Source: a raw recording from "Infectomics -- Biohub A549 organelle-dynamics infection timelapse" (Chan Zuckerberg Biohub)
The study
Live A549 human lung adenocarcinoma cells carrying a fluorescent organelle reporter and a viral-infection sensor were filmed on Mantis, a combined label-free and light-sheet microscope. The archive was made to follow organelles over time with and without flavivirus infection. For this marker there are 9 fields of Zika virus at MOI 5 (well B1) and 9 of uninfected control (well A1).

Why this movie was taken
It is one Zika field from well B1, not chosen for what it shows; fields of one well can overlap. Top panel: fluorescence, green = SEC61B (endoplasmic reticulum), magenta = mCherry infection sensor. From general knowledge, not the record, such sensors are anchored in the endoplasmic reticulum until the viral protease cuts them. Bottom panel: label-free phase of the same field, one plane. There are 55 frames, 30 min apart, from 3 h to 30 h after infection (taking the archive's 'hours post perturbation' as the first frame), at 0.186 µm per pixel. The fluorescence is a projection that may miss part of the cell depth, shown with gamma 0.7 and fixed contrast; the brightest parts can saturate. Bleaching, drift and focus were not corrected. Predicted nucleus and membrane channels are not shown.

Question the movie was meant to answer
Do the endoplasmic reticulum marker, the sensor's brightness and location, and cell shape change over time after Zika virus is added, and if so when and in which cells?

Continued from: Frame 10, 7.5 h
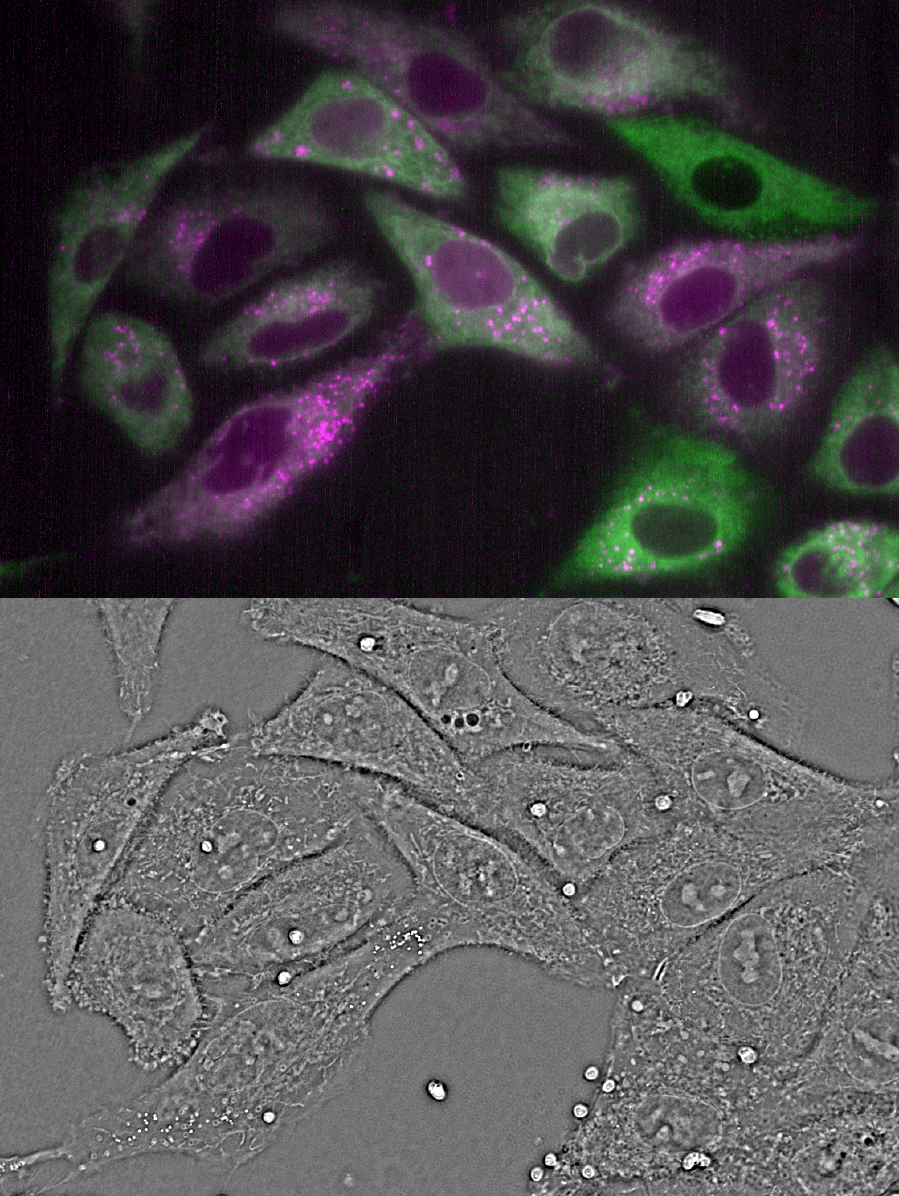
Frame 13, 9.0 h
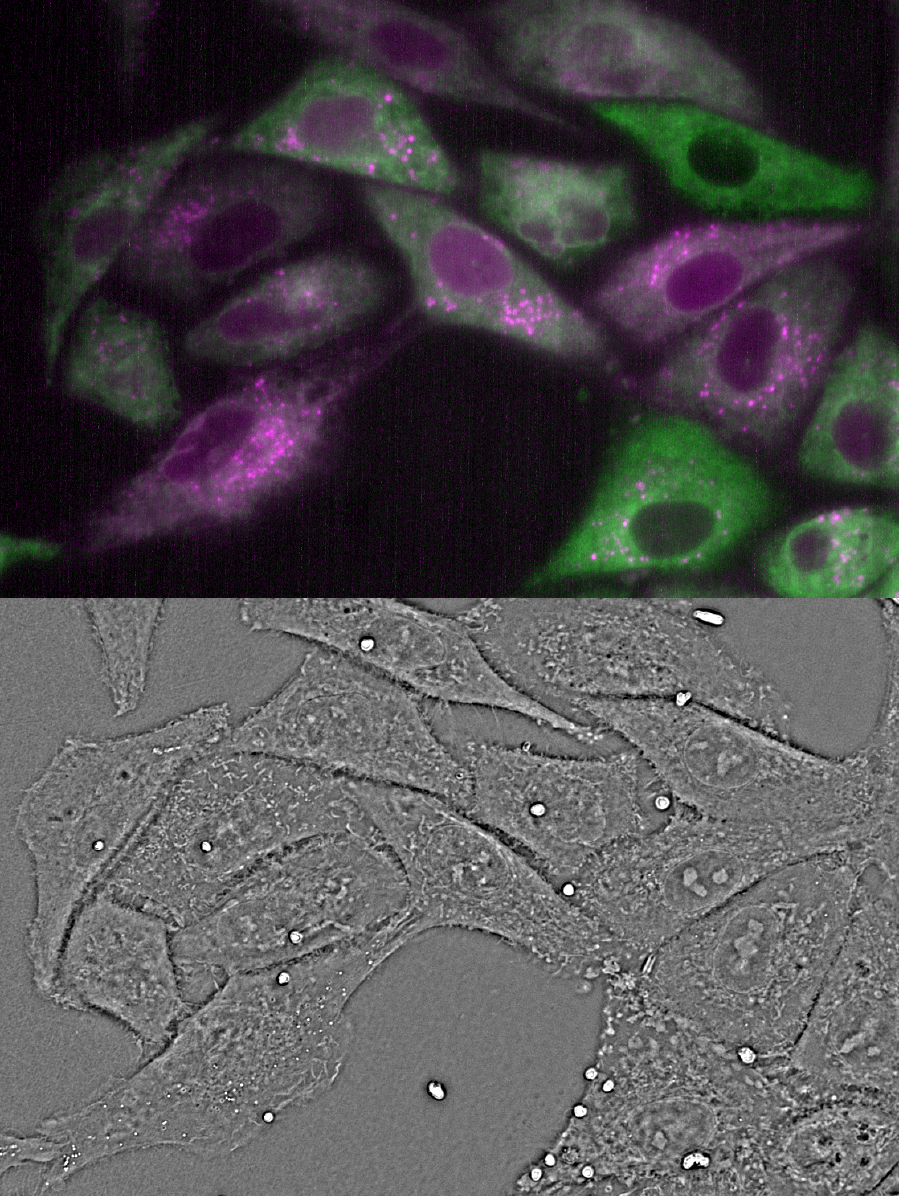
The cells at the outer margin are re-spreading, so the compaction I noted at 7.5 h was transient motility rather than mitotic entry or cell death. The lower one becomes a flat polygon fitted against its neighbours by 9 h, while the upper one extends a broad sheet outward.

The elongated cell also reorganises: it pushes a lobe into the gap from 8 h while its process to the central cell thins to fine strands. Its sensor vesicles withdraw from that process toward the nucleus, but its refractile granules spread out along it, further evidence that these are separate populations. The central cell's sensor vesicles draw into a tight cluster by 9 h, probably by inward microtubule transport.

The compact cell's nucleus smooths at 8 h, then is deeply lobed again by 9 h, so its deformation fluctuates.

In the upper paired weak-SEC61B cell, nuclear mCherry is now about a fifth above its 3 to 7 h level, a first small rise. The central cell's nucleus looks clearer, but its mCherry is level and the change is mainly loss of SEC61B haze. Protease cutting remains unproven, and no compact viral-type ER mass is evident.

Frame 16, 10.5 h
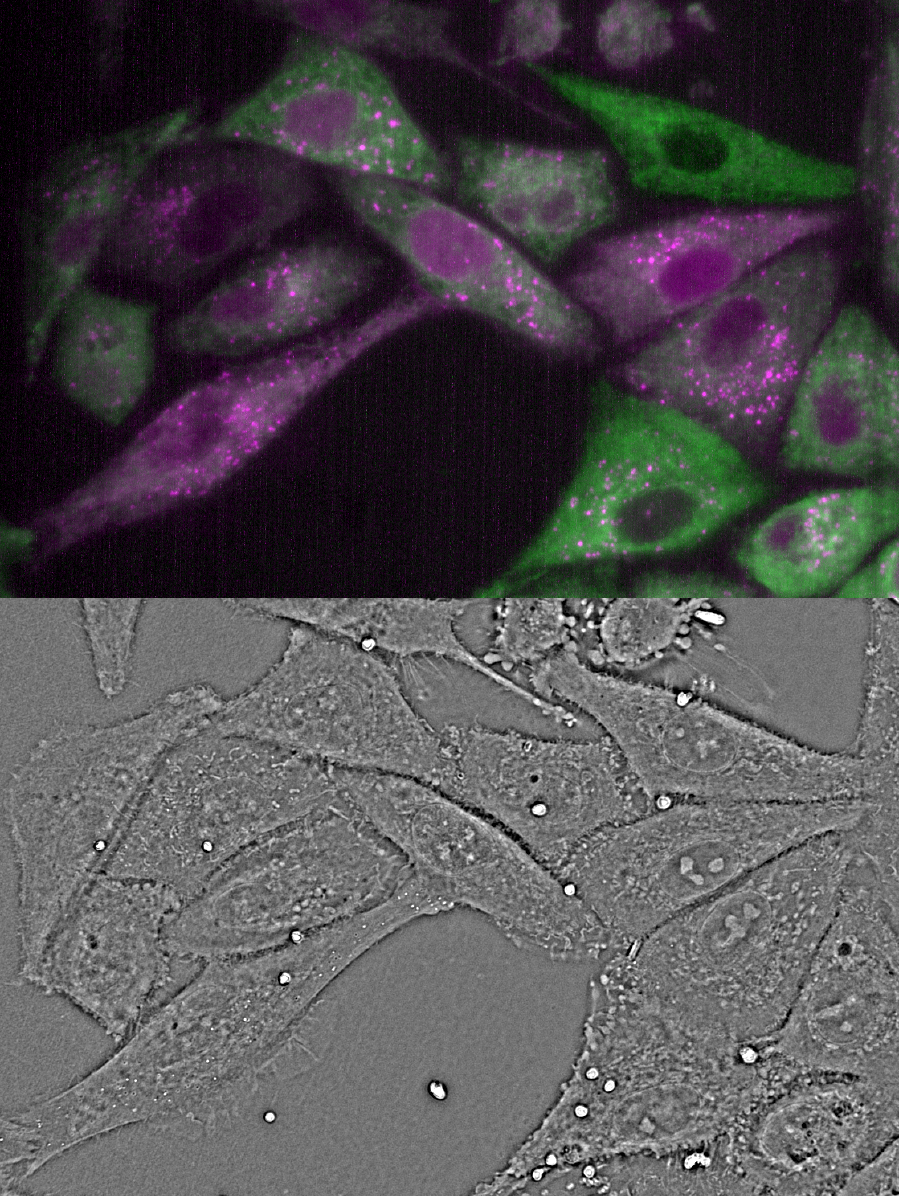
A broad cell at the upper edge, beside the spindle-shaped bright-SEC61B cell, abruptly abandons its spread shape. It is flat at 9.5 h and contracts into a teardrop by 10 h. At 10.5 h two rounded, bleb-bordered bodies occupy its place, with retraction fibres and small fragments beside them. Rapid mitosis with blebbing daughters or apoptotic breakup could explain this. No chromosomes are labelled, so re-spreading or further disintegration must decide.

The elongated cell withdraws its gap-facing lobe, leaving fine retraction fibres, while its process to the central cell thickens with ER. The cell becomes a tense spindle as contraction redistributes its cytoplasm. Sensor vesicles in the central cell disperse from their 9 h cluster, and discrete puncta appear across the compact cell, whose nucleus remains bilobed. Outward transport is likely, though softer nuclear outlines at 10.5 h suggest the optical level also shifted.

The viral protease has probably become active in some cells. Nuclear mCherry climbs steadily in the upper paired cell, to about 60% above its early level, and roughly doubles in the cell at the outer edge beside the pair, while SEC61B over those nuclei scarcely grows, as freed sensor entering the nucleus would do. In other work a similar reporter begins to relocate about 8 h after dengue infection (PMC9640912). No compact ER mass forms.

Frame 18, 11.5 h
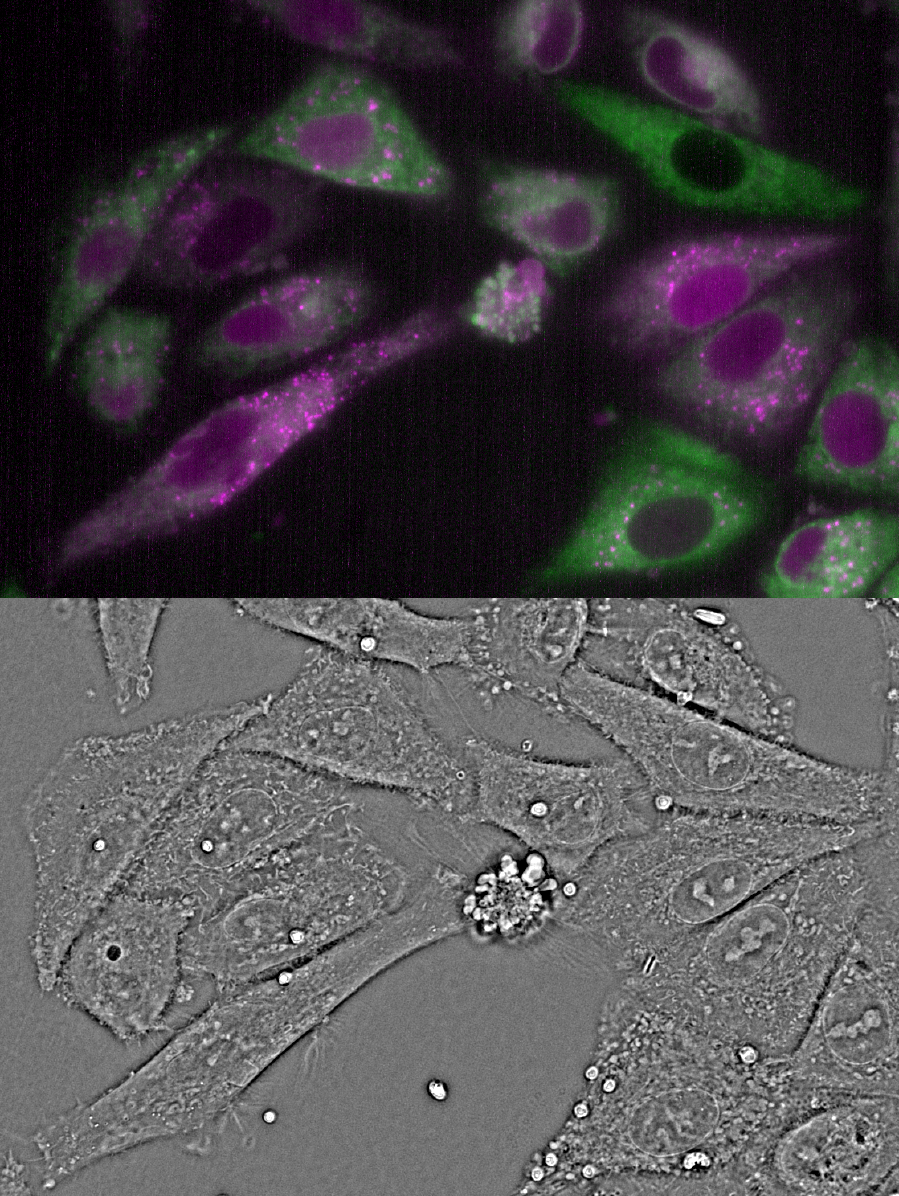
The central cell has probably begun apoptosis. It is still spread at 11 h, though some sensor puncta are larger and brighter. By 11.5 h it has collapsed into a refractile cluster of blebs, leaving retraction fibres anchored around it, as actomyosin contraction would produce. The blebs keep SEC61B, and a compact mCherry-bearing body, perhaps the nucleus, sits at one side, so this looks like packaging rather than lysis. No viral ER mass or nuclear sensor jump preceded it, so I cannot attribute it to Zika.

The two rounded bodies at the upper edge each now hold a SEC61B-rimmed nucleus, which makes mitosis the answer to the 10.5 h question. The daughter nearer the spindle-shaped cell's middle flattens by 11 h; its sister stays thicker with a rounded border. The flattened daughter already has dense SEC61B packed in a notch of its nucleus, so this patch formed as the cell left mitosis.

Nuclear mCherry keeps rising in the upper paired cell, to about twice its 3 h level by 11.5 h, and in the cell at the outer edge beside the pair; the lower paired cell has hardly changed. Nuclear outlines sharpen at 11.5 h, so refocusing may contribute, but nuclei in uninfected fields do not brighten then. Protease cutting is the likeliest cause.

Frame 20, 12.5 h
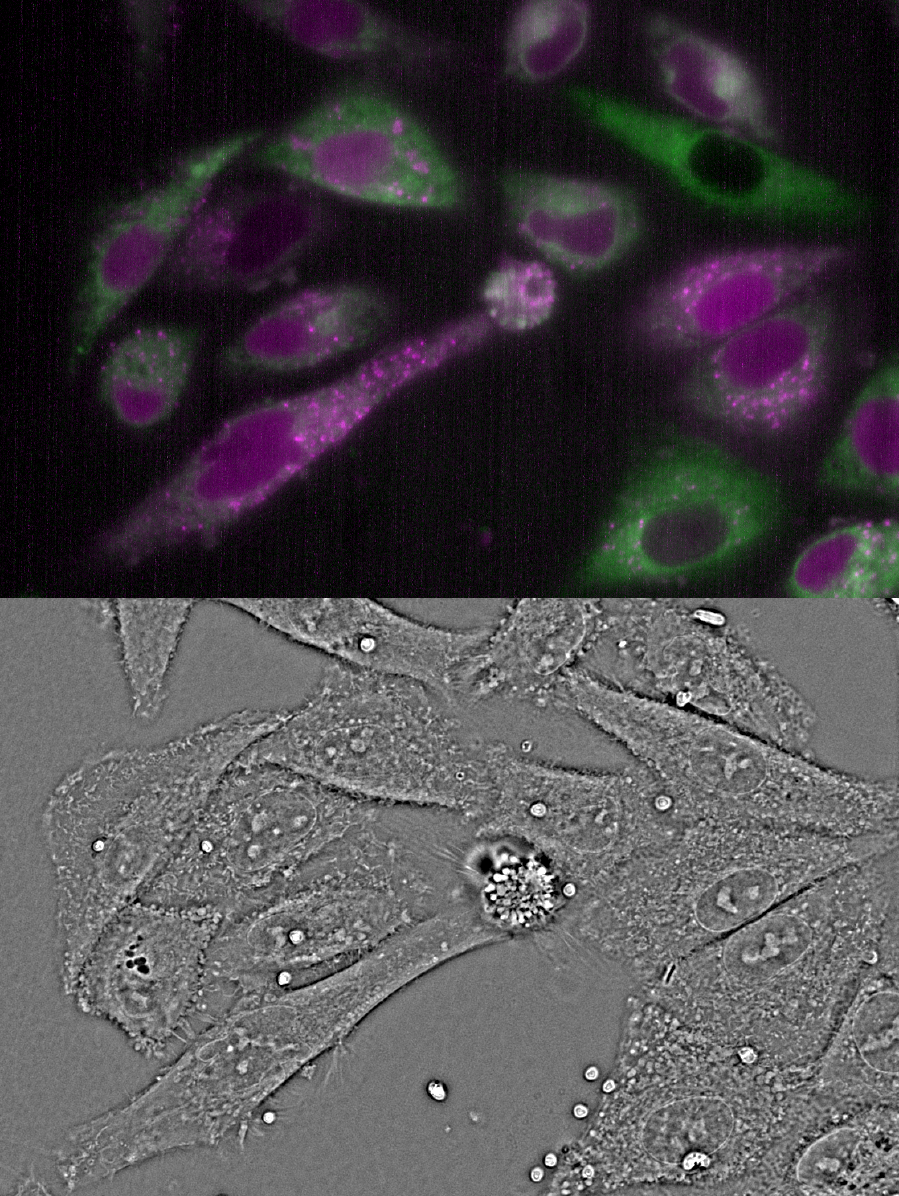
The central cell is proceeding with what is probably apoptosis: its bleb cluster stays intact at 12 h, then packs into a rounder body by 12.5 h. The SEC61B-poor, mCherry-filled protrusion shrinks away between these times. It was therefore more likely a bleb that excluded ER than the nucleus I suggested, and its diffuse mCherry hints that some sensor is soluble. Both markers remain in the body, arguing against complete lysis.

Nuclear mCherry holds at its new high level in the upper paired cell and now climbs in the lower paired cell and the elongated cell, even as fluorescent puncta soften. The two outer-margin cells also hold clearly filled nuclei. A sharper focus explains this less easily, so the case for protease cutting strengthens, though changing optical level still matters.

SEC61B stays packed against the indented nucleus of the upper-right cell, which is the daughter that flattened after the 10.5 h division. Because the patch dates from mitotic exit, post-mitotic crowding of ER around the centrosome is as good an explanation as viral remodelling. The lower outer-margin cell's single phase-dark vacuole becomes a cluster at 12.5 h, suggesting endosomal or lysosomal vacuolation.

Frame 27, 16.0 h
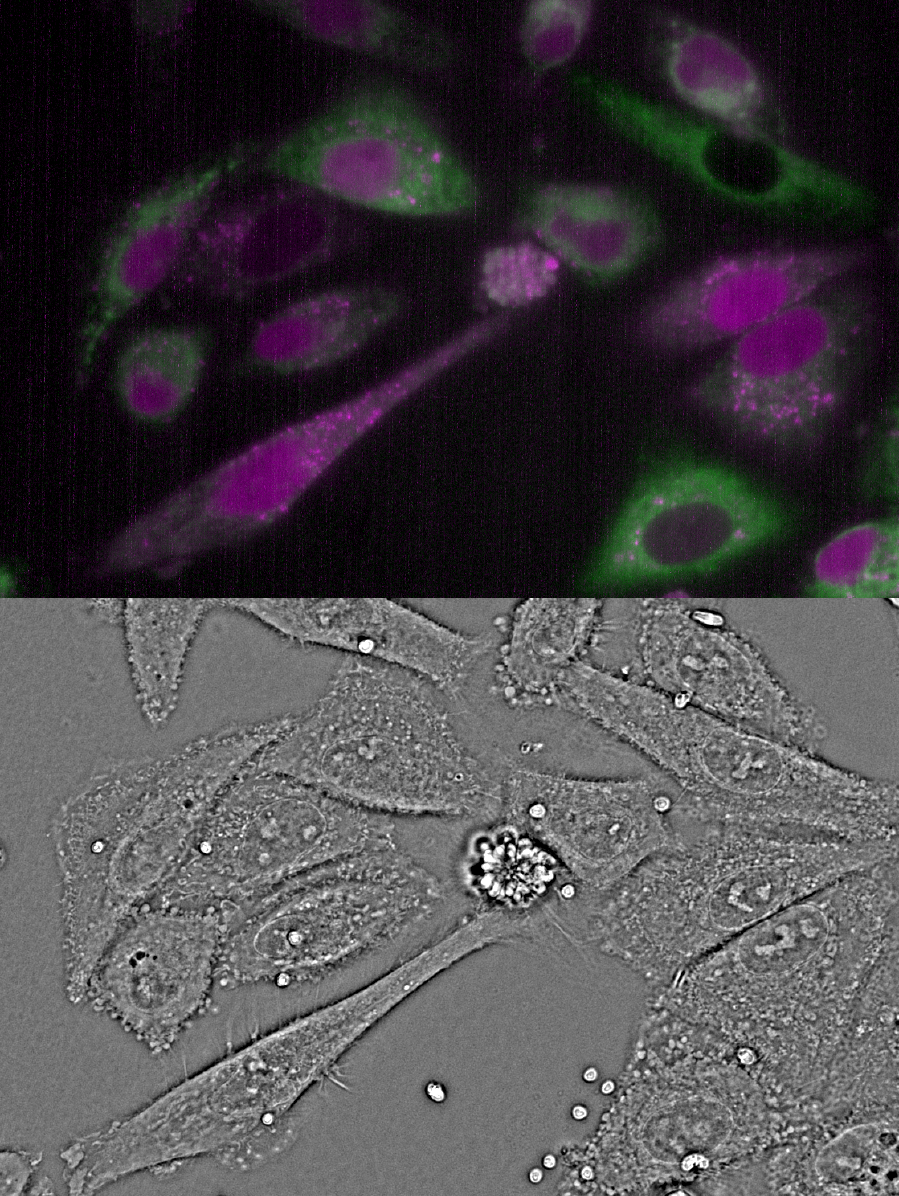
Viral protease activity now looks likely in several cells, and it advances at different times in each. Nuclear mCherry stays on a plateau in the upper paired cell, which it reached by 11.5 h, while it still climbs in the lower paired cell, by about a quarter, and most steeply in the elongated cell. In the cell beside the upper outer-margin cell, which also carries sensor puncta, the nucleus stays dim, and the bright-SEC61B cell below the pair barely changes. Nuclei in uninfected fields do not fill in this way. Such persistent, cell-specific gain is hard to explain by focus and fits cut sensor entering nuclei, although rising sensor expression could add to it. The spindle-shaped cell's dark nucleus says little, because that cell has almost no sensor.

The elongated cell's process narrows by 15 h and its sensor puncta fade or retreat toward the nucleus; contraction and inward transport would explain this. Its oval neighbour withdraws its thin edge, leaving retraction fibres.

The dead cell's ring-like cavity disappears by 14 h and its blebs lose SEC61B relative to mCherry, yet they stay together, suggesting ER marker degradation without full rupture.

SEC61B still forms a dense patch against the upper-right daughter's nucleus. It has outlasted the division by over 5 h, which makes a local ER rearrangement likelier but not specifically a viral one. The lower outer-margin cell's vacuole cluster shrinks, arguing against progressive vacuolation.

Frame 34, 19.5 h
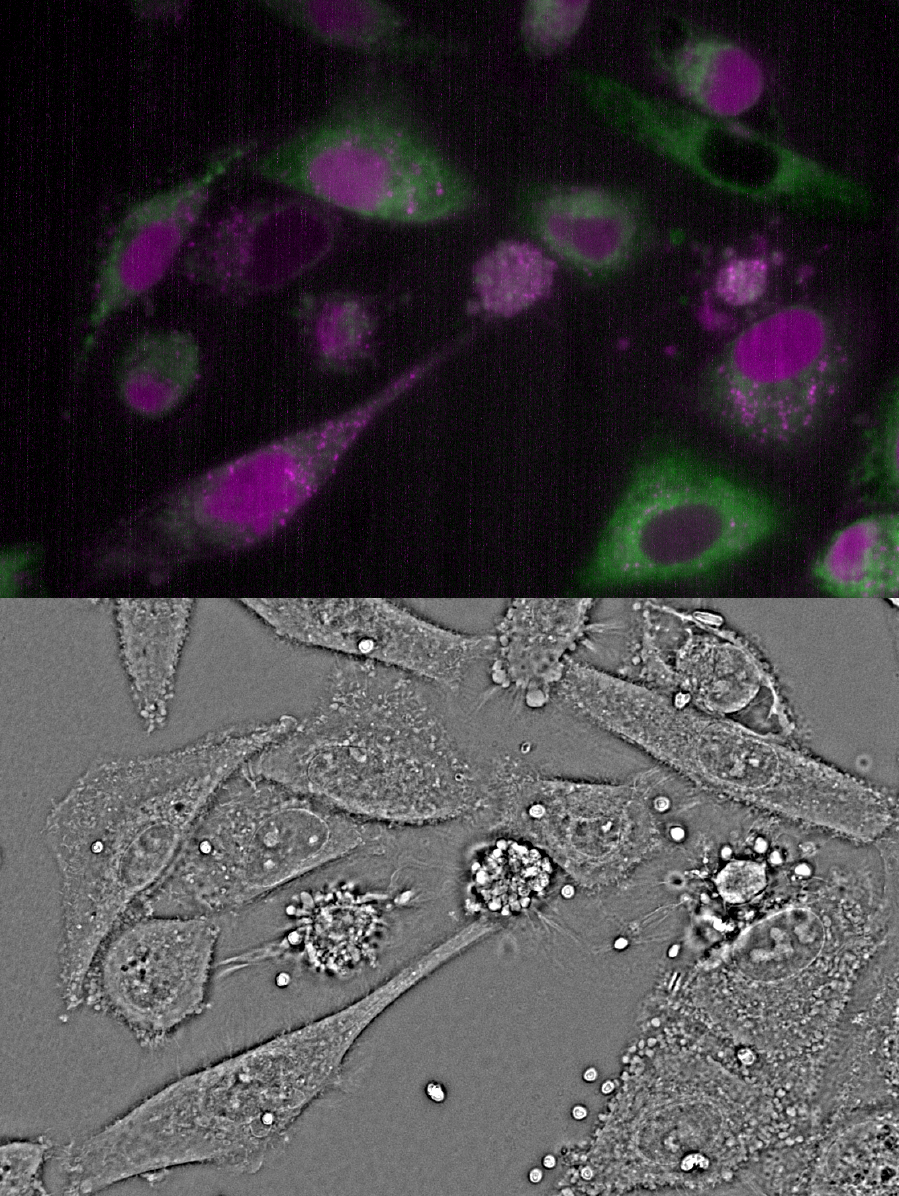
Two more cells die, probably by apoptosis. The upper paired weak-SEC61B cell and the oval neighbour of the elongated cell are both still spread at 17.5 h, but by 18 h they have collapsed into refractile blebs. The paired cell then breaks up further, and by 19.5 h separate mCherry-bearing bodies surround its remnant. The oval cell stays a bleb cluster on retraction fibres while its mCherry fades.

The paired cell was the strongest candidate for protease cutting, so infection could have triggered its death. However, its lower partner and the elongated cell remain spread with similarly bright nuclear mCherry, so the signal does not set an immediate time of death.

The upper-right cell now shows the strongest combined change: clear compartments appear at its ends from 17.5 h and enlarge, and by 19.5 h its nucleus is rounder and about twice as rich in mCherry as at 12.5 h, with SEC61B packed on one side. In other work, Zika causes ER-derived vacuolation (PMC6971992). Here a thin SEC61B rim borders the upper compartment at 19.5 h, which would fit an ER origin, although ER squeezed around another kind of vacuole would look the same.

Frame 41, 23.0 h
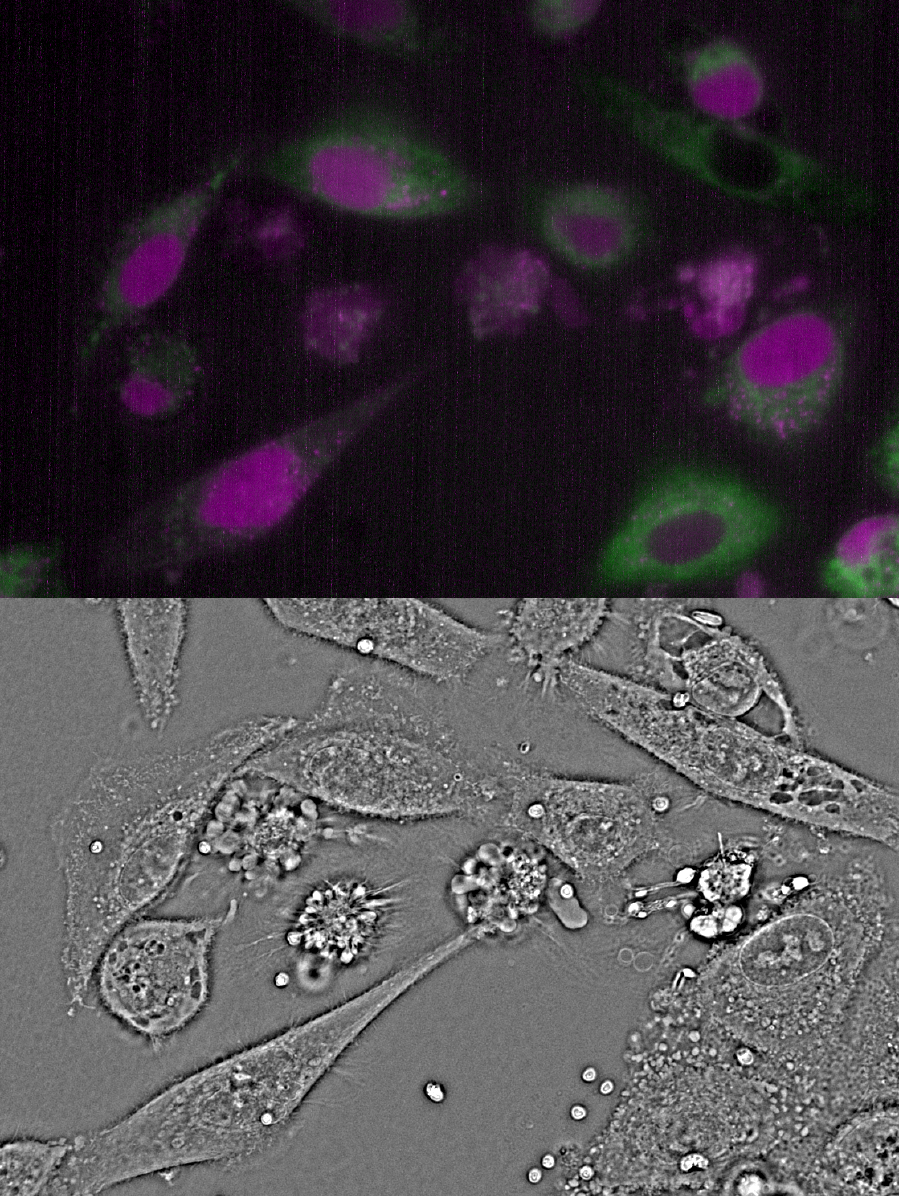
Another cell dies abruptly, probably by apoptosis: the weak-SEC61B cell beside the upper outer-margin cell is still spread at 22 h, contracts with blebs by 22.5 h, and is a bleb cluster by 23 h. Its nuclear mCherry was dim throughout, whereas brighter-nucleus cells such as the surviving paired cell and the elongated cell stay spread. Nuclear sensor level therefore predicts death poorly here.

Vacuolation now also appears in the spindle-shaped cell, where clear compartments form at one end by 22 h and enlarge as SEC61B dims. Its nucleus stays mCherry-dark, but this cell has had almost no sensor from the start, so it cannot show whether the protease is active; stress or infection could both be responsible. The upper-right cell keeps its large compartments, with SEC61B now capping its round nucleus, which holds ever more mCherry. The lower outer-margin cell rounds up and its vacuoles become prominent again, so their earlier shrinkage was temporary.

The central corpse grows a smooth, faintly mCherry-filled blister by 23 h, probably osmotic swelling as its membrane fails, the late phase after uncleared apoptosis.

